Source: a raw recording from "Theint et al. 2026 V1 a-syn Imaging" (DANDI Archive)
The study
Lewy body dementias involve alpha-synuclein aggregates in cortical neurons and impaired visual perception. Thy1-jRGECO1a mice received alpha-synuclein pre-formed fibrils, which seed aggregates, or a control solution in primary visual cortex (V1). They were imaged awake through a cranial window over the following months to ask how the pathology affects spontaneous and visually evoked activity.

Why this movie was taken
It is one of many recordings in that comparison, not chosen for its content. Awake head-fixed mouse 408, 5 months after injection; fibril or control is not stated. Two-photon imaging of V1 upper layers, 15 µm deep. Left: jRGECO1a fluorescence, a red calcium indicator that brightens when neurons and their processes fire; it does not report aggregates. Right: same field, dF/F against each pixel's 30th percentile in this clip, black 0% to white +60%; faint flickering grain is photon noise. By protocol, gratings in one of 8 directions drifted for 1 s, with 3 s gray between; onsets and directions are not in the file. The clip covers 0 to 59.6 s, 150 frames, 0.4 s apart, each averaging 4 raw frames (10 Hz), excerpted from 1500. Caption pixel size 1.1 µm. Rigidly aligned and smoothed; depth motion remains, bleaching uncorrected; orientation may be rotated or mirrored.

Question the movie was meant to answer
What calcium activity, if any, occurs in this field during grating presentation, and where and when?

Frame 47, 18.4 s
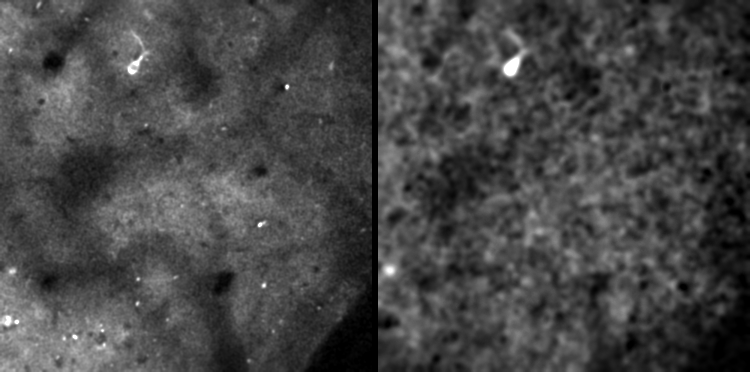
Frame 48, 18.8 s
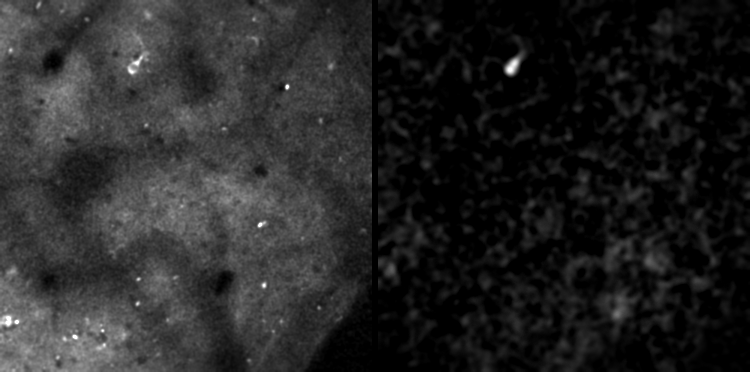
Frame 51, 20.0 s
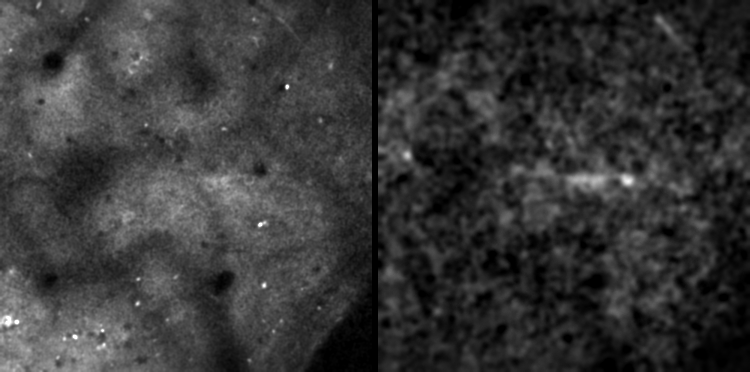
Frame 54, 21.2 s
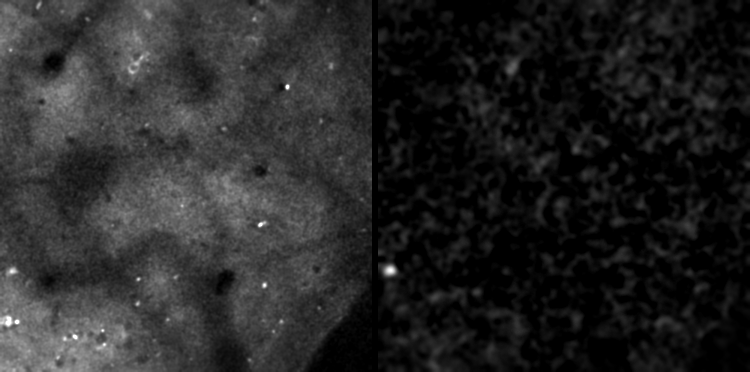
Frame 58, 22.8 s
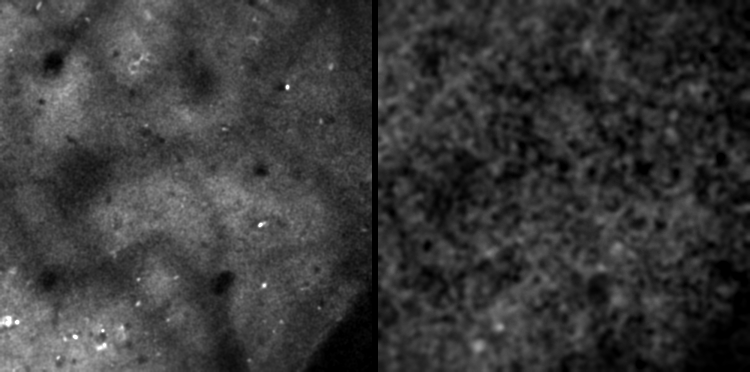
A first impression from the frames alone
A probable small layer 1 neuron is silent for 18 s, then fires three bursts 2.4 s apart and a longer one later. Frames and notes: the body peaks at 18.4, 20.8 and 23.2 s, which are equal 2.4 s steps and not the 4 s grating cycle, and it saturates again at 32.4 to 32.8 s. The first three bursts come with, or about one frame after, shared neuropil rises (18.4, 20.4, 22.8 s). The last comes with only a mild rise. Inference: the cell may have been recruited in a bout of arousal-linked or intrinsic slow rhythm and not by individual gratings. Three intervals sampled at 0.4 s could match by chance.

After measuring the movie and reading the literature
One superficial neuron flashes four times; rhythm unproven
One neuron near the brain surface really brightens four times in a minute, but with four flashes timed in 0.4-second steps neither a regular rhythm nor a link to, or independence from, the visual gratings can be established.

The tests that matter most cannot be run: grating onsets, behaviour and the full 10 Hz recording are missing. What drives this cell is therefore untested. One neuron in one movie is described.

What is seen: a cell with a dark nucleus and a single tapering process flashes four times, at 18.4, 20.8, 23.2 and 32.4-32.8 s. All four of four bursts light soma and process together, 8-15 noise SD above the surrounding ring, and 5-11 times the 99.9th percentile of the same shape placed elsewhere. Averaging four raw frames, smoothing and rigid alignment could not create this shape, and frame shifts are tiny. One burst, at 18.4 s, falls in a frame of poor image quality; three do not. A weak rise at 8.8-9.2 s means the cell was not wholly silent before.

Averaging and excerpting can, however, have produced the regularity. Peak bins are 2.4 s apart, but bins are 0.4 s wide; weighted centres give 1.98-2.21 s, then 2.40-2.67 s. Three events in such a bout look equally spaced by chance 14% of the time, 37% within one frame. Expected beats at 25.6, 28.0 and 30.4 s are missing. The 60 s excerpt cannot show whether the bout recurs.

The claim that gratings are not responsible is also unproved. Other sites' focal events cluster at one phase of a 4 s cycle (30 of 51 events in two of ten bins, p=0.004), and two of four bursts fall there while two do not. But the clustering fades to p=0.15 when poor-quality frames are dropped and p=0.09 with one vote per frame; 2.0 s fits better than 4 s, this movie's neuropil shows only a weak 4 s component (p=0.15), and no other grating movie has significant focal locking. Neuropil locking at 4 s is clear in three of four other grating movies and absent in the black-screen one, so grating responses exist in the dataset, but onsets here stay unknown.

All four bursts lie near a field-wide rise (1.7% by chance), yet 15 of 19 such rises have no burst. A state change is plausible: V1 layer 1 interneurons follow running (PMC11247929) and respond to basal forebrain stimulation (PMC3540901). Neither behaviour nor cell class is known here.

Best reading, about 65%: ordinary sparse firing with a short cluster. The source paper could not be opened. Nothing here bears on fibrils: the group is unstated. Beyond the nearest opened work nothing new remains.

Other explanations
1) Arousal or locomotion bout recruiting the cell (~20%, may add to the above). For: 3 of 4 bursts within about 5 s; 4 of 4 near global peaks (1.7% by chance; circular shift p<0.01, 134 shifts); V1 layer 1 interneurons follow running (PMC11247929). Against: 15 of 19 global peaks have no burst; neuropil was as high at 8.4-13 s with only a weak response; no pupil or running data; cell class unknown. Untested. 2) Partly or wholly grating-driven (~8%). For: 2 of 4 bursts 12 s apart at the putative phase, a weak rise 12 s earlier at 8.8 s. Against: 2 of 4 off it, most cycles without response, and the phase estimate itself is fragile. Sparse tuning cannot be excluded. 3) Intrinsic 2.4 s rhythm (~5%). For: all 4 peak bins fit, and one centroid window leaves the second interval at 2.40 s. Against: first interval 1.98-2.21 s in all windows, missing beats, chance rate. 4) Depth motion or neuropil contamination as the cause (~2%). For: 1 of 4 bursts in a poor-quality frame; bright puncta correlate 0.58 with global brightness. Against: cell-shaped, nucleus-sparing signal far above ring and shifted footprints; 3 of 4 bursts in normal-quality frames.

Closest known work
Nearest opened: PMC11247929 (passages): V1 layer 1 LAMP5 interneurons, awake two-photon; spontaneous activity correlates with running. Same: layer 1 of V1, awake. Differs: identified cells, behaviour measured; no 2.4 s bursts in the passages read. PMC3540901 (passages): layer 1 cells (~20-90 um) activated by basal forebrain stimulation; differs: stimulated, other labelling. PMC6181368 (passages): Thy1-jRGECO1a lines, layer 2/3 and 5 labelling, grating responses, half-decay 110-180 ms; differs: 100-250 um, anaesthetised, no layer 1 cell in the passages read. PMC5519560 (passages): V1 neuropil responds to gratings more reliably than cells and is spatially coherent; differs: layer 2/3, other indicators. PMC8643497 (passages): fibril-seeded mice, raised spontaneous activity in S1 layer 2/3; no bearing on one cell. PMC10963032 and PMC6226614 not opened, leads only. Left as new: nothing beyond one more sparsely active superficial cell.

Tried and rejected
Periodogram of the cell: main periods 12 and 60 s, 2.4 s minor. Four-burst fit to 2.4 s gives R=1.0, rejected as circular. Absolute grating phase carried over from other movies: phases disagree, dropped (inferred). Block map of 4 s power: high relative to most control periods (mean 0.035 against 0.003-0.024), but the 4.4 and 5.0 s controls are also raised and the residual peaks lie mostly at field edges. Focal-event 4 s phase: significant in the main movie as first run, p=0.05-0.84 in the other four grating movies, and lost after image-quality exclusion, so I no longer treat it as dating the gratings. My earlier use of centroids 2.09 and 2.67 s as evidence against equality is softened: they depend on the window.

